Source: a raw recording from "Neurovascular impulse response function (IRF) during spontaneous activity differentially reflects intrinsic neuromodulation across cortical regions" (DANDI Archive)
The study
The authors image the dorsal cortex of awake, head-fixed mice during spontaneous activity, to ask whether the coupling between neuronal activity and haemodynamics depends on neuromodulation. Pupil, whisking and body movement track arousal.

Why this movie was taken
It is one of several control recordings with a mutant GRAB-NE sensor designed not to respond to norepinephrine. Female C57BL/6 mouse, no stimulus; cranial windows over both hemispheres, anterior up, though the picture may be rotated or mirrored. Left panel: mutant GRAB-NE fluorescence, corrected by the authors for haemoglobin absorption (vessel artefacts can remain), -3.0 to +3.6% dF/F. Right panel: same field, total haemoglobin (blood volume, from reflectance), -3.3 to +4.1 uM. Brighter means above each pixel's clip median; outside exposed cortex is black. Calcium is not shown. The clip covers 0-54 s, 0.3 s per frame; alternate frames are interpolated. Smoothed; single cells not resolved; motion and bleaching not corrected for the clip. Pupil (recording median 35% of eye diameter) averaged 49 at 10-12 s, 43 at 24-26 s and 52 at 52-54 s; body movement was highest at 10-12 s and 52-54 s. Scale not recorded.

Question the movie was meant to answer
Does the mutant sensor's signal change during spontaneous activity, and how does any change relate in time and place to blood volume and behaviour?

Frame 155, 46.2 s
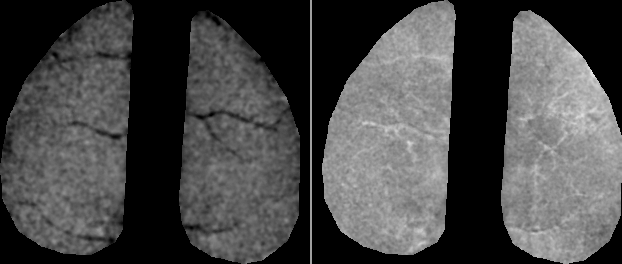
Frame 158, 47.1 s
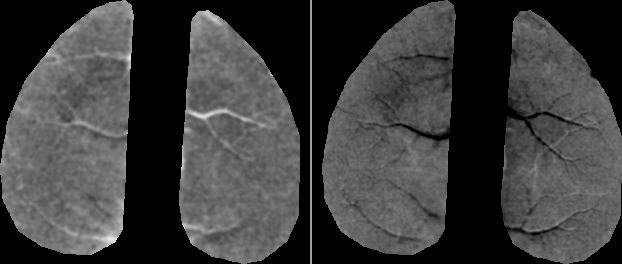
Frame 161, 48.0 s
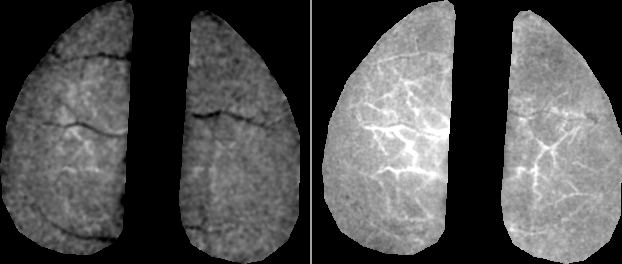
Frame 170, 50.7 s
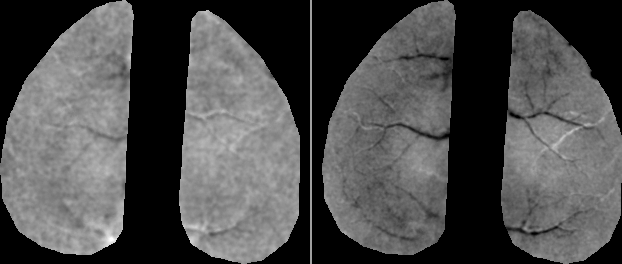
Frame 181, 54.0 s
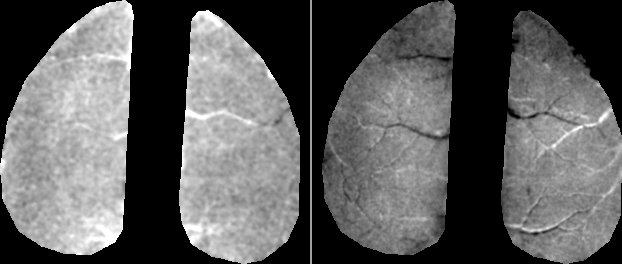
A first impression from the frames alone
Norepinephrine-insensitive sensor rises and stays high after blood volume returns. The notes report tissue signal climbing from 1.1% at 52.2 s to 2.0% at 53.4 s, still 1.6% at 54.0 s, while the blood deficit recovers. The frames show both hemispheres bright at 52.2 and 54.0 s despite very different haemoglobin. The sensor is designed not to bind norepinephrine, so this arousal-shaped rise is unexplained by ligand or instantaneous volume. Flavoprotein autofluorescence, oxygenation error, pH sensitivity of the fluorophore or axial movement are candidates (inference). The clip ends before recovery, and unpublished details of the correction are not given.

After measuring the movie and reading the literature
Norepinephrine-blind control sensor still brightens as the pupil widens
A brain sensor altered so that it should not detect norepinephrine still brightened by 1-2% when one mouse became aroused, beyond what blood volume at that moment accounts for; the cause is untested but is more likely optical than chemical.

The tests that would settle the cause cannot be run on these files: separate oxy- and deoxyhaemoglobin, registered raw frames, a fluorophore-free mouse. What follows is a measured rise and an inferred cause.

The mutant GRAB-NE sensor is the study's check that green brightening during arousal means norepinephrine. Over the last seconds of this clip it brightens anyway. Tissue signal goes 0.93, 1.58, 1.87, 1.48% from 52.2 to 54.0 s while total haemoglobin recovers from -1.56 to +0.41 uM. Every smoothed pixel rises, edge and centre alike, and the closing six-sample mean, 1.18%, exceeds any earlier one, 0.77%. 'Stays high' is the weak part: two samples, then the clip ends.

Over the whole clip the sensor follows pupil diameter, r=0.84, and 0.76 without the ending. A second recording of this mouse gives 0.82 but 0.46 without its ending. The other two mice show no overall pupil coupling (0.05, 0.16), though one has a closing rise. Seven of eight pupil dilations across three movies came with an upward change, but only two of eight, both in this clip, stand clear of ordinary variation. Movement onsets do no better than chance, 8 of 14. So strong coupling is shown in one mouse of three.

Blood volume at that instant is not the cause: r=-0.16, and pixels back at baseline haemoglobin were still up 1.92%. That does not clear haemodynamics or movement. During the closing rises veins are bright in the sensor panel and dark in haemoglobin, with vessel edges that mark lateral shift. A shift index, which responds in proportion to injected shifts, tracks pupil in this mouse but not the others. A model of shift, vessels and haemoglobin fitted to this recording predicts the whole closing rise of the other recording (1.21 against 1.12%), but the reverse predicts only 0.33 of 1.18%, and models trained on earlier times predict almost none. Shift and arousal coincide, so the optical account is favoured, at 0.57, not proved.

The chief rival is a true change in green emission, from flavoproteins or pH. The nearest paper, PMC12119086, found that inert GFP brightens about 1% at locomotion onset, that widefield GRAB-NE1m resembles GFP, and that responses largely vanish without a fluorophore. An arousal signal in an inert sensor is therefore expected in kind. What remains new is narrow: it persists after haemoglobin correction, in a ligand-insensitive GRAB-NE, in one mouse.

Median subtraction and detrending cannot create the rise; the clip's ending at a dilation inflates correlations. The source paper was not found, and the record reports no mutant result. I score this as a confirmed, modest caveat.

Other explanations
1. Real green-light change without ligand (flavoprotein autofluorescence, pH), about 0.22. For: global; pupil-linked in this mouse; not explained by HbT; residual in 717 still follows pupil after the optical model. Against: in PMC12119086 widefield responses were greatly attenuated or absent without a fluorophore, though uncorrected and at locomotion onset. pH untested.
2. Tissue movement alone (axial or tilt), about 0.11. For: lateral shift index tracks pupil in one mouse. Against: edge and centre rise equally; multi-second climb; 8 of 14 movement onsets only. Axial motion not measurable.
3. Residual ligand binding or another transmitter, about 0.04. For: pupil-shaped. Against: sensor design. No blockade recording of a mutant mouse to test it.
4. Instantaneous blood volume, about 0.03: r -0.16 (717), -0.17 (716, 723), +0.24 (719).
5. Drift, bleaching or lamp, about 0.03: drift t=0.2 (717), 1.1 (716), but 4.7 in 723, so 723 is a weak repeat.
6. Excerpting: three of four mutant clips end in dilation, which inflates whole-clip correlations (716 falls from 0.82 to 0.46) and hides the decay.

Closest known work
Nearest: PMC12119086 (opened). Same - activity-independent GFP brightens about 1% at locomotion onset (two-photon), strong widefield GFP responses, widefield GRAB-NE1m resembles GFP; attributed to haemodynamic occlusion because it is attenuated without a fluorophore. Differs - uncorrected, locomotion onset rather than pupil, no mutant GRAB. Left as new: a ligand-insensitive GRAB-NE, after haemoglobin correction, still following pupil in one mouse (two recordings).
PMC11177117 (opened): same type of microscope and correction, GRAB-ACh; no mutant sensor in the passages read.
PMC5759369 (opened in part): flavoprotein autofluorescence corrected for blood absorption, awake mice, sensory-evoked; not arousal, no GRAB.
PMC11209646 (abstract only): global voltage and haemodynamic signals correlate with arousal; no inert sensor.

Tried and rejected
- HbT with 0-4.2 s history: R2 0.11 (717), 0.18 (716), 0.18 (719), 0.30 (723); the 717 tail remains.
- Vessel/shift model trained on earlier times: fails on all three tails. Trained across recordings: 717 to 716 works, 716 to 717 does not. The sensor-panel vessel term is partly circular, so HbT-panel-only results are also given.
- Shift index calibrated on synthetic shifts of a vessel template, not on real raw frames.
- Movement as the driver: 8 of 14 onsets are followed by a rise, no better than chance; it matters in 719 (t=3.4) only.
- Raw-data handling: a per-pixel clip median is constant in time and cannot make a rise; a linear detrend over the recording cannot make a 3 s rise; tissue choice changes it little. Taking every 6th frame unaveraged can alias heartbeat and breathing into the +/-0.4% jitter; a sustained six-sample rise from aliasing is unlikely but not excluded. The clip ends at the peak, so decay is unseen.
- Pupil lead or lag: peaks at lag 0 in 717 and 716; 2 s bins too coarse.
- Real GRAB-NE comparison: uninformative.
- A last search for mutant GRAB-NE controls was refused, quota used.

